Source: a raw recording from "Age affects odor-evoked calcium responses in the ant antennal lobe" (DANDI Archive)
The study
The authors image odour responses in the antennal lobe of living clonal raider ants (Ooceraea biroi) and ask whether odour coding differs between young, nurse-like ants (about two weeks old) and older, forager-like ants (about two months old). Ants received five general odorants, two alarm pheromones or paraffin oil solvent; odours were at 3% or 48%.

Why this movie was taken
It is one of many recordings in that comparison, not chosen for what it shows. A 61-day-old worker (clonal line B; ie1-DsRed, ObirOrco-QF2, 15xQUAS-GCaMP6s) was given 3% ethanol, triggered from 2.4 to 7.4 s. GCaMP6s reports calcium in Orco-positive olfactory sensory axons in the glomeruli. Right antennal lobe; up is lateral, right anterior (the picture may be rotated or mirrored). Two-photon volumes, 40 frames 1.21 s apart, 0 to 47.18 s; 0.385 µm pixels. Top row: mean of 4 planes 25-70 µm deep; bottom: mean of 4 planes 85-130 µm deep. Left: fluorescence, contrast set per row. Right: dF/F against the first 3 volumes (dark grey none, brighter a rise, black a fall). Only 8 of 33 planes are used, so some glomeruli are missed. Planes are aligned in x and y only; depth motion and bleaching can mimic changes.

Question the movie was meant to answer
Does calcium in the glomeruli change around the ethanol stimulus in this older ant and, if so, where, when and for how long?

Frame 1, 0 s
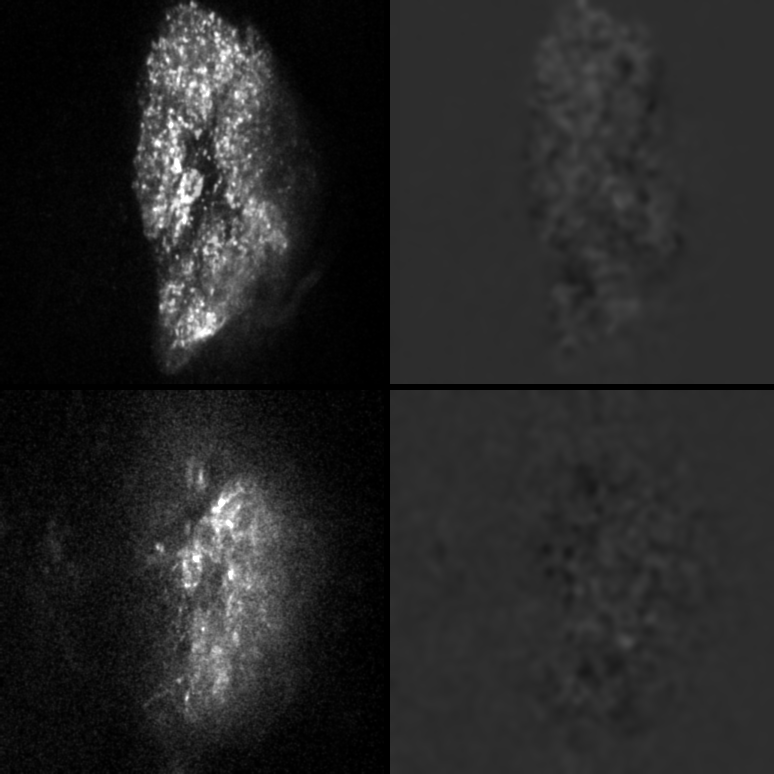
The antennal lobe is the ant's first olfactory relay. Axons of Orco-positive sensory neurons run in from the antenna and end in glomeruli, where they contact projection neurons and local interneurons. In insects generally, axons expressing the same receptor converge on one glomerulus, so an odour's identity is carried by which glomeruli it activates; clonal raider ants have roughly 500. Odorant binding opens receptor-Orco cation channels, spikes travel down the axons, and calcium enters their terminals, where GCaMP6s brightens. The signal therefore reports sensory input, not the lobe's output.

Before the ethanol trigger, the lobe is at rest. In the shallower planes the axon terminals form a dense, punctate neuropil around a dark core poor in labelled axons, with one outlined, probably glomerular, profile beside it. The deeper planes show sparser, streaky label, probably axon bundles and the terminals they supply, dimmed by scattering. Resting brightness reflects GCaMP expression and axon density as well as calcium, so bright spots need not be active. The dF/F maps show only weak mottling with no glomerulus-shaped rise, though this volume is part of its own baseline. Ethanol at 3% will now test whether any of these inputs respond in an older, forager-age worker.

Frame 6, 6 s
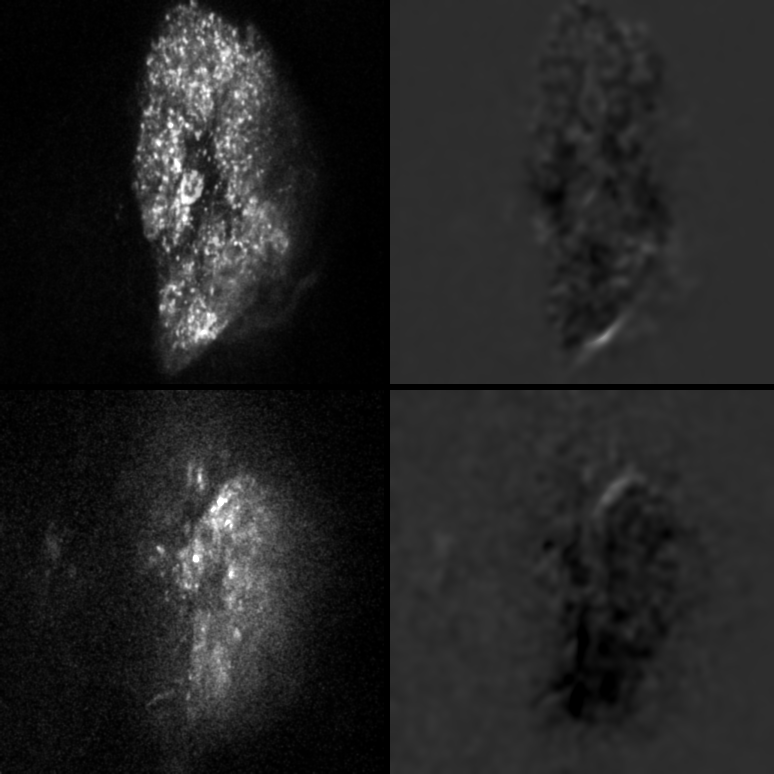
About 3.6 s into the ethanol command, the sensory axons show no clear, sustained glomerular calcium rise. What changes most is probably the lobe's position. At 2.4 s, as the command begins, several deep structures brighten by about a quarter in one step: the paired spots lateral to the main neuropil and fine terminals along its posterior edge. They had been below baseline at 1.2 s, sharpen as they brighten, and mostly fade by 5 s, so they were probably moving through focus before odour could act. A thin crescent then brightens along the medial-anterior margin of the shallower neuropil, about 25% at 5 s and 50% by 6 s. In this latest volume the deeper neuropil abruptly dims, by about a fifth at its medial end and much less laterally, while a second crescent lights its lateral edge. The deep ring-like profile blurs and medial streaks fade.

Activated glomeruli should brighten as compact patches in place, so rims paired with broad loss fit tissue shifting or tilting through the planes better. Odorants can suppress sensory neurons in insects, but that would not redraw anatomy or brighten edges, though a small suppression could be hidden here. The movement might be spontaneous or the ant reacting to the stimulus; this cannot tell which. A weak response, or one in unsampled planes, remains possible.

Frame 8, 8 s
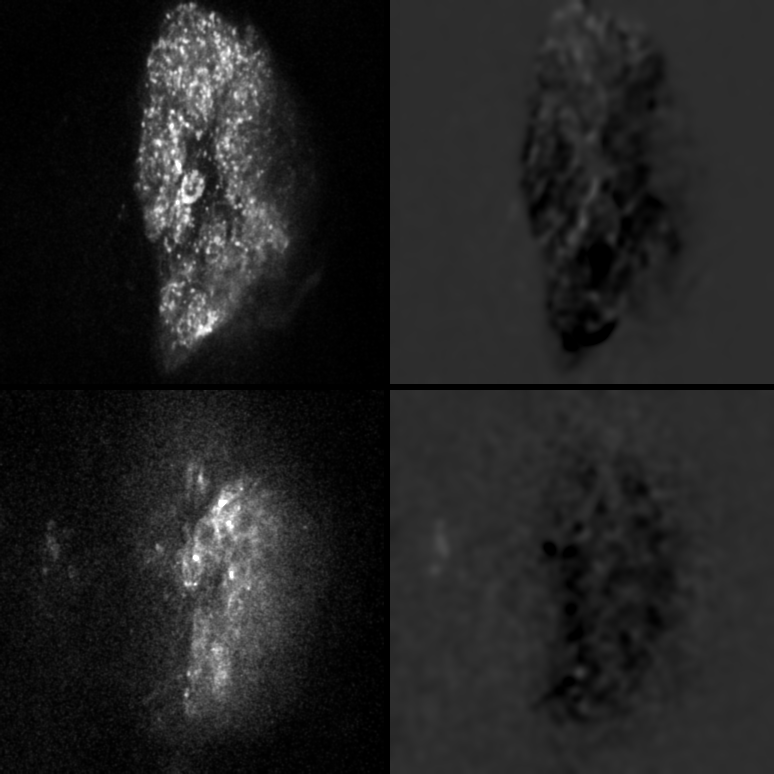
The sensory terminals still show no clear glomerular calcium rise as the ethanol command ends, and the lobe probably swings in a new direction. At about 7 s the deeper neuropil regains only about half of its lost brightness and its lateral crescent fades, while the shallower crescent persists; at 8 s the deeper neuropil dims again. By 8 s that medial-anterior margin has flipped from a rise of about 50% to a deep fall, joined by a dark patch just medial to the core. GCaMP6s is slow, so a true response should fade gradually rather than swing well below baseline in one 1.2 s step.

The anatomy changes as well: ring-like, probably glomerular, outlines become clearer near the medial end, and the deeper ring-like profile blurred at 6 s sharpens again. Different slices of the same axon terminals are probably entering the planes. A faint deep cluster posterior to the main neuropil, already dimly present at the start, brightens from 6 to 8 s as its separate spots come into sharper view. This might be calcium, but refocusing of the whole cluster explains it at least as well. A small ethanol response could still be hidden.

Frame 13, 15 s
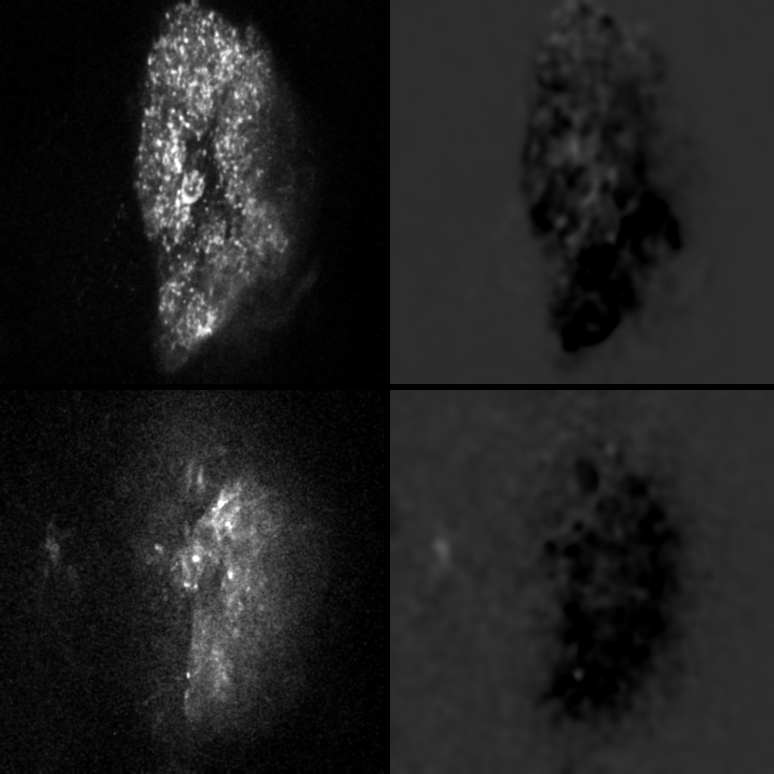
The sensory terminals show no widespread delayed glomerular rise in the seven seconds after the ethanol command ends, but one small shallow patch merits caution. At the posterior-lateral edge of the core, a compact area about 5 µm across climbs about 15-20% above baseline from 11 s and stays there. Its onset, some 3.5 s after the command, could suit slow calcium in one glomerulus or part of one. However, a paler lobule of axon terminals also bulges into the core there, so new tissue entering the plane is the likelier cause.

Elsewhere the medial half of the shallower neuropil and most of the deeper neuropil sink to roughly three-quarters of their starting brightness, while the lateral shallower terminals change much less. This uneven loss suggests the lobe is still moving and settling at a new depth or tilt. At 10 s a thin rim lights just outside the dark medial margin, with faint arcs anterior to it, and both are nearly gone by 12 s. The deep loss eases only slightly at 11-12 s before deepening again.

Bleaching may add to the dimming. Lasting suppression of sensory input can't be excluded, though it would not explain the moving rims. The deep posterior patch stays raised without decay, which fits tissue that shifted into the plane at least as well as a brief odour response.

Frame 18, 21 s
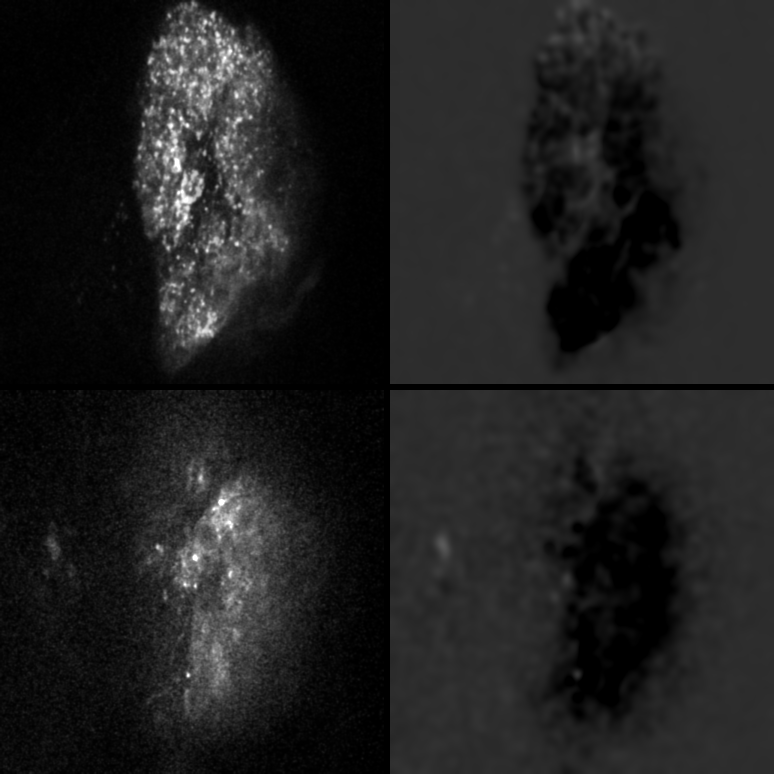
The sensory terminals still give no clear glomerular calcium rise tied to ethanol, now about 13 s after the command ended, and the lobe is probably still shifting in depth. The medial neuropil and deeper axons dim further, mainly from 18 s, and by 21 s the loss extends along the shallower terminals anterior to the core. The lateral shallower terminals dip at 19 s and then partly recover, which steady bleaching alone would not produce. The small patch at the core's edge, near 20% above baseline at 17-18 s, drops to baseline in that same 19 s volume and partly returns by 21 s. A one-step loss shared with its neighbours suggests movement rather than a decaying calcium signal.

The faint arcs anterior to the medial end return at 18-19 s and are gone by 21 s. Their thin, curved form, outside the punctate neuropil, suggests a tissue border or fibre crossing the plane rather than an active glomerulus. The deep posterior patch weakens by about a third at 17 s, with its brightest part displaced about 3 µm, and then returns, strengthening the movement explanation over a slowly decaying odour response. Bleaching probably contributes to the overall decline, and lasting suppression of sensory input can't be separated from it here.

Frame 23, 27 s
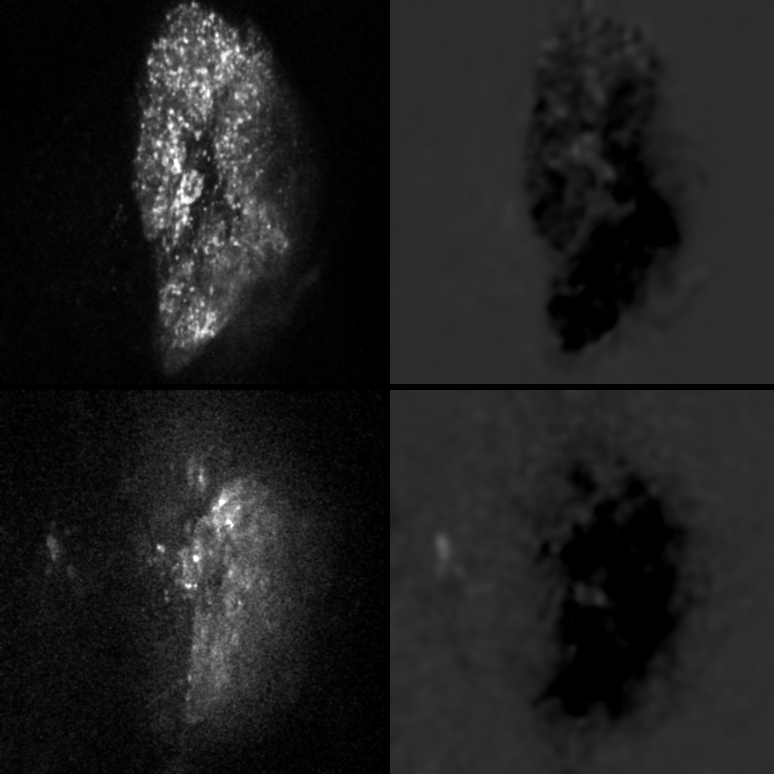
About 19 s after the ethanol command ended, the sensory terminals still show no widespread glomerular activation, but one small deep patch now merits caution. Near the posterior edge of the deeper neuropil, midway along it, a compact area emerges by 24 s and returns to about its starting brightness, while the axons around it stay far below theirs. Against that general loss, its persistence could suit a local calcium rise, perhaps spontaneous. However, it appears some 16 s after the command ended, as the surrounding deep label becomes more diffuse and streaky, so different axon terminals entering the plane is the likelier explanation.

The thin arcs anterior to the medial end brighten again at 22-23 s and fade by 24 s, further evidence of a border or fibre moving through focus. Part of the shallower medial loss breaks up by 25-27 s, so that decline isn't purely bleaching. The deep posterior patch climbs a little further, from about 20% to nearly 30% above baseline by 24 s, and holds there. A sustained rise this long after the stimulus is unlike a brief odour response.

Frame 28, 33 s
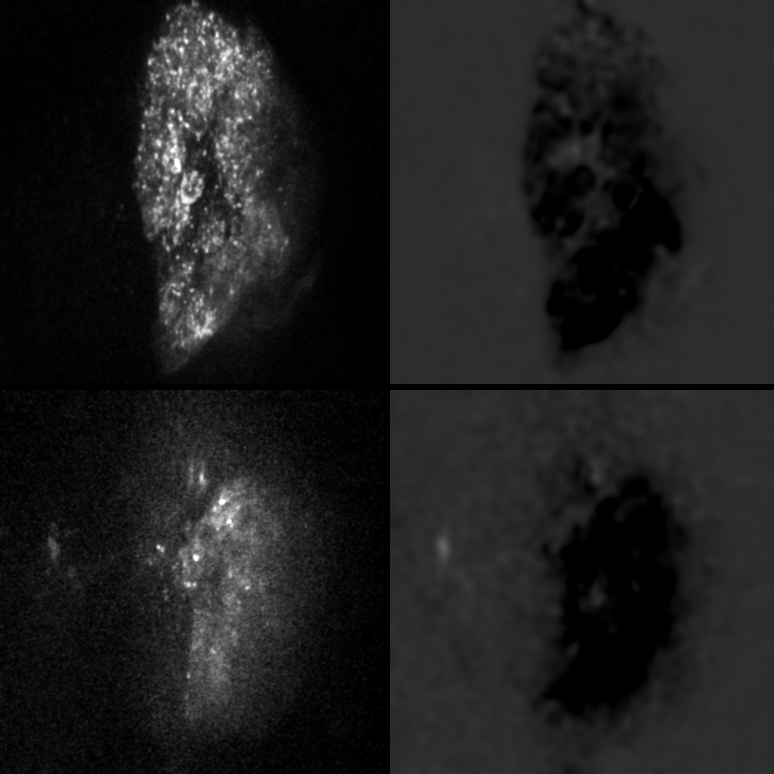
The sensory terminals still show no clear glomerular calcium rise, now about 25 s after the ethanol command ended. The small deep patch flagged at 27 s peaks slightly above baseline at 28 s, then dims to just below it by 33 s. A spontaneous calcium transient could decay this way, but so could terminals slipping back out of the plane.

In the shallower planes, the losses beside the core gather by 33 s into several rounded, glomerulus-sized dark patches, one over the outlined profile, which is now about a fifth below its starting level, while the patch at the core's posterior-lateral edge stays about 10% above baseline. Individual glomeruli could be losing resting calcium, but probably their terminals are shifting in depth by different amounts, on top of bleaching. The thin arcs anterior to the medial end flare again at 28 s and fade by 30 s, so movement continues. At 33 s, paired deep spots lateral to the main neuropil sharpen, leaving a small rise beside a fall, as expected from a shift. The deep posterior patch remains raised, without a clear odour-like decay.

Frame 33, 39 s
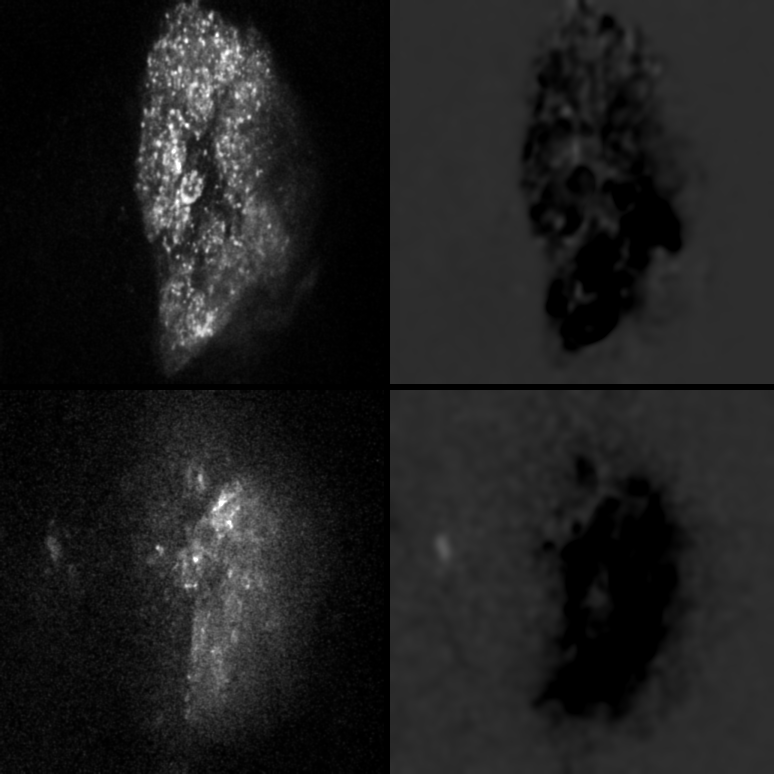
The sensory terminals still show no clear glomerular calcium rise, about 31 s after the ethanol command ended, and the lobe probably keeps making small shifts in depth. The patch at the core's posterior-lateral edge climbs from about 10% to 20% above baseline at 34-35 s, then falls back to about 10% by 36 s. A brief spontaneous calcium event could do this, but the thin arcs anterior to the medial end also flare at 36 s and are nearly gone by 38 s, so movement is the likelier cause. The small deep patch sinks about 10% below baseline at 34-36 s.

From 35 s, thin branching lines near baseline divide the medial loss into rounded, glomerulus-sized compartments. They probably follow glomerular borders, where a small displacement swaps dim seams for labelled axons, so they needn't mark active input. The small rise beside the deep lateral spots disappears by 34 s, as a passing shift would predict. The deep posterior patch remains raised, and the widespread losses persist, with bleaching probably contributing.

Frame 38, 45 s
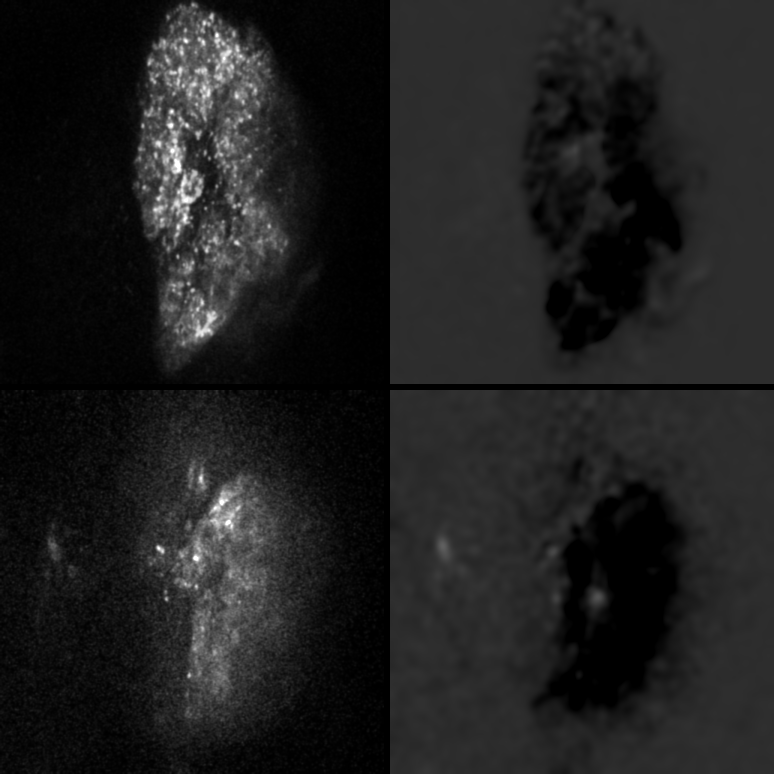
The sensory terminals show no clear ethanol response through 45 s, about 38 s after the command ended, while the lobe probably keeps shifting in depth. At 41 s a thin rim flares along the medial-anterior margin of the shallower neuropil together with the anterior arcs, and the rim is gone by 42 s. The rounded loss over the outlined profile then softens slightly, while terminals anterior to the core darken from 42 to 44 s. Such opposite, uneven changes fit tilting tissue better than bleaching or uniform suppression of sensory input.

The small deep patch flagged at 27 s recovers to slightly above baseline at 40 s, passes 10% by 42 s and reaches about 20%, its strongest level so far, at 44-45 s. A spontaneous calcium event in one glomerulus is possible, but nearby fine spots brighten and the lateral paired spots regain signal from 42 s, so labelled axons re-entering the plane are likelier. The deep posterior patch stays raised. A weak ethanol response hidden by movement, or in unsampled planes, can't be excluded.

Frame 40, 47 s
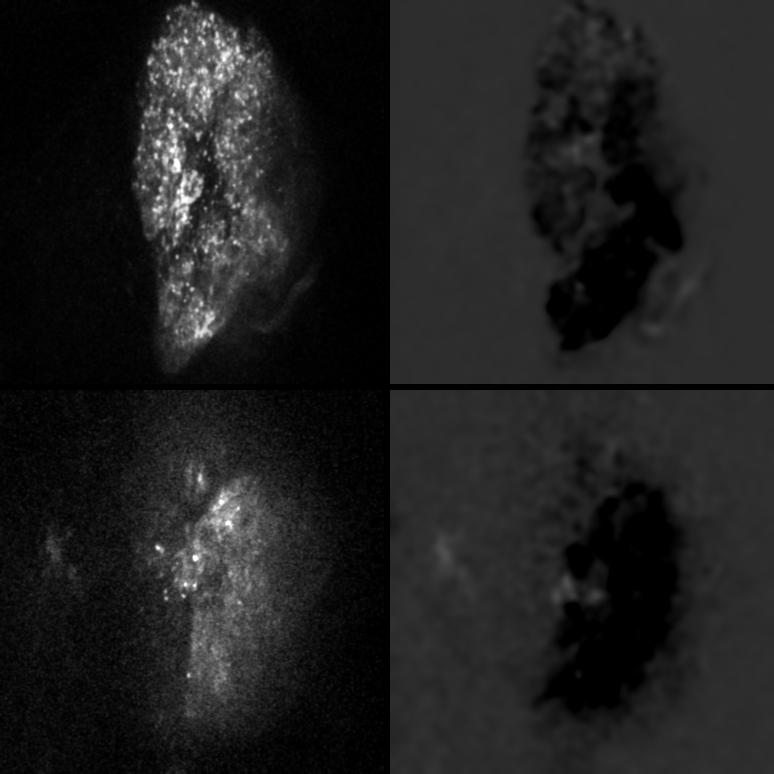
The sensory terminals end the recording, about 40 s after the ethanol command ended, without a convincing odour response, and the lobe is probably still moving. At 46 s the anterior arcs flare and persist into 47 s, while fine spots at the posterior edge of the deeper neuropil brighten in a cluster beside the small patch flagged at 27 s. By 47 s the more lateral of these spots fade, leaving a compact rise next to that slightly dimmer patch. Spontaneous calcium in a few axons could contribute, but the simultaneous arcs favour labelled axons shifting through focus. The deep posterior patch also turns more diffuse, as tissue leaving focus would.

Over the whole recording, no compact rise is clearly tied to 3% ethanol in time. Movement and bleaching probably account for most of the change, so this trial doesn't show that the older ant fails to sense ethanol: weak, suppressive or unsampled responses remain possible.

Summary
Odorants open receptor-Orco channels in the ant's antennal sensory neurons. Their spikes admit calcium into axon terminals in the glomeruli, brightening GCaMP6s, so the signal reports sensory input rather than lobe output. At 0 s the terminals formed dense, punctate neuropil around a core poor in labelled axons, with sparser, streaky label deeper. During the ethanol command (2.4-7.4 s), no sustained compact glomerular rise was clear. Deep lateral structures flashed about 25% brighter at 2.4 s. A crescent then lit the medial-anterior margin at 5-7 s and flipped to a fall by 8 s, while the deeper neuropil dimmed at 6 s, regained about half at 7 s and dimmed again. These reversals, with changing anatomical outlines, suggest that the lobe moved through the planes. By the end, medial shallower and deeper terminals had lost roughly a quarter to a third of their brightness, lateral shallower ones under a tenth. Arcs outside the neuropil flared repeatedly until 47 s. Movement plus bleaching probably explains most of this, though lasting suppression remains possible.

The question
The movie answers this only partly. Fluorescence changed around the stimulus, but no calcium rise can be assigned to ethanol, so a responding glomerulus, onset and duration can't be given. The same ant's solvent-only recording shows the same deep lateral structures dip at 1.2 s and rise at 2.4 s, reaching about 60% at 3.6 s, while in its second 3% ethanol recording they darken at 3.6 s. That early flash is therefore neither ethanol-specific nor repeatable. Two sites come closest in time. The deep posterior patch rose from 6 to 8 s, but weakened and shifted at 17 s, returned, reached about 30% and was still raised at 47 s. The patch at the core's edge rose 15-20% from 11 s, dropped out for one volume at 19 s and mostly stayed up afterwards; no matching rise was found there in the second ethanol recording, though the planes match imperfectly. Both are unlike a decaying response. The small deep patch appeared only at about 24 s and peaked near 20% at 44-45 s. A weak, suppressive, unsampled or movement-masked response can't be excluded, and one trial says nothing about age.

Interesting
1. The profile beside the core looks ring-like throughout. Sensory axons may end mainly in the glomerulus's outer shell, as in honeybees, where stained axons keep mainly to the outer regions of glomeruli [PMC4148592]. Moderately sure of the ring, unsure of its cause. Test: high-resolution stacks with synaptic and projection-neuron labels.

2. The early displacements at 2-8 s overlap the odour command. A similar jolt at the start of the solvent trial makes ethanol itself an unlikely cause; airflow, or the ant moving its antennae or head muscles, could contribute, or the ant moved spontaneously. Low confidence in any link, since these structures were already changing at 1.2 s and movement continued to 47 s. Test: film the antennae during repeated ethanol, solvent and blank trials, tracking depth with a calcium-insensitive label.

3. Three sites, the isolated deep posterior patch, the small recurring deep patch and the patch at the core's edge, stay near or above baseline for long periods while most surrounding neuropil falls. They could be separate axon groups with spontaneous activity, but terminals moving into focus are likelier. Low confidence in activity. Test: analyse all 33 planes with three-dimensional registration, then record longer without odour.

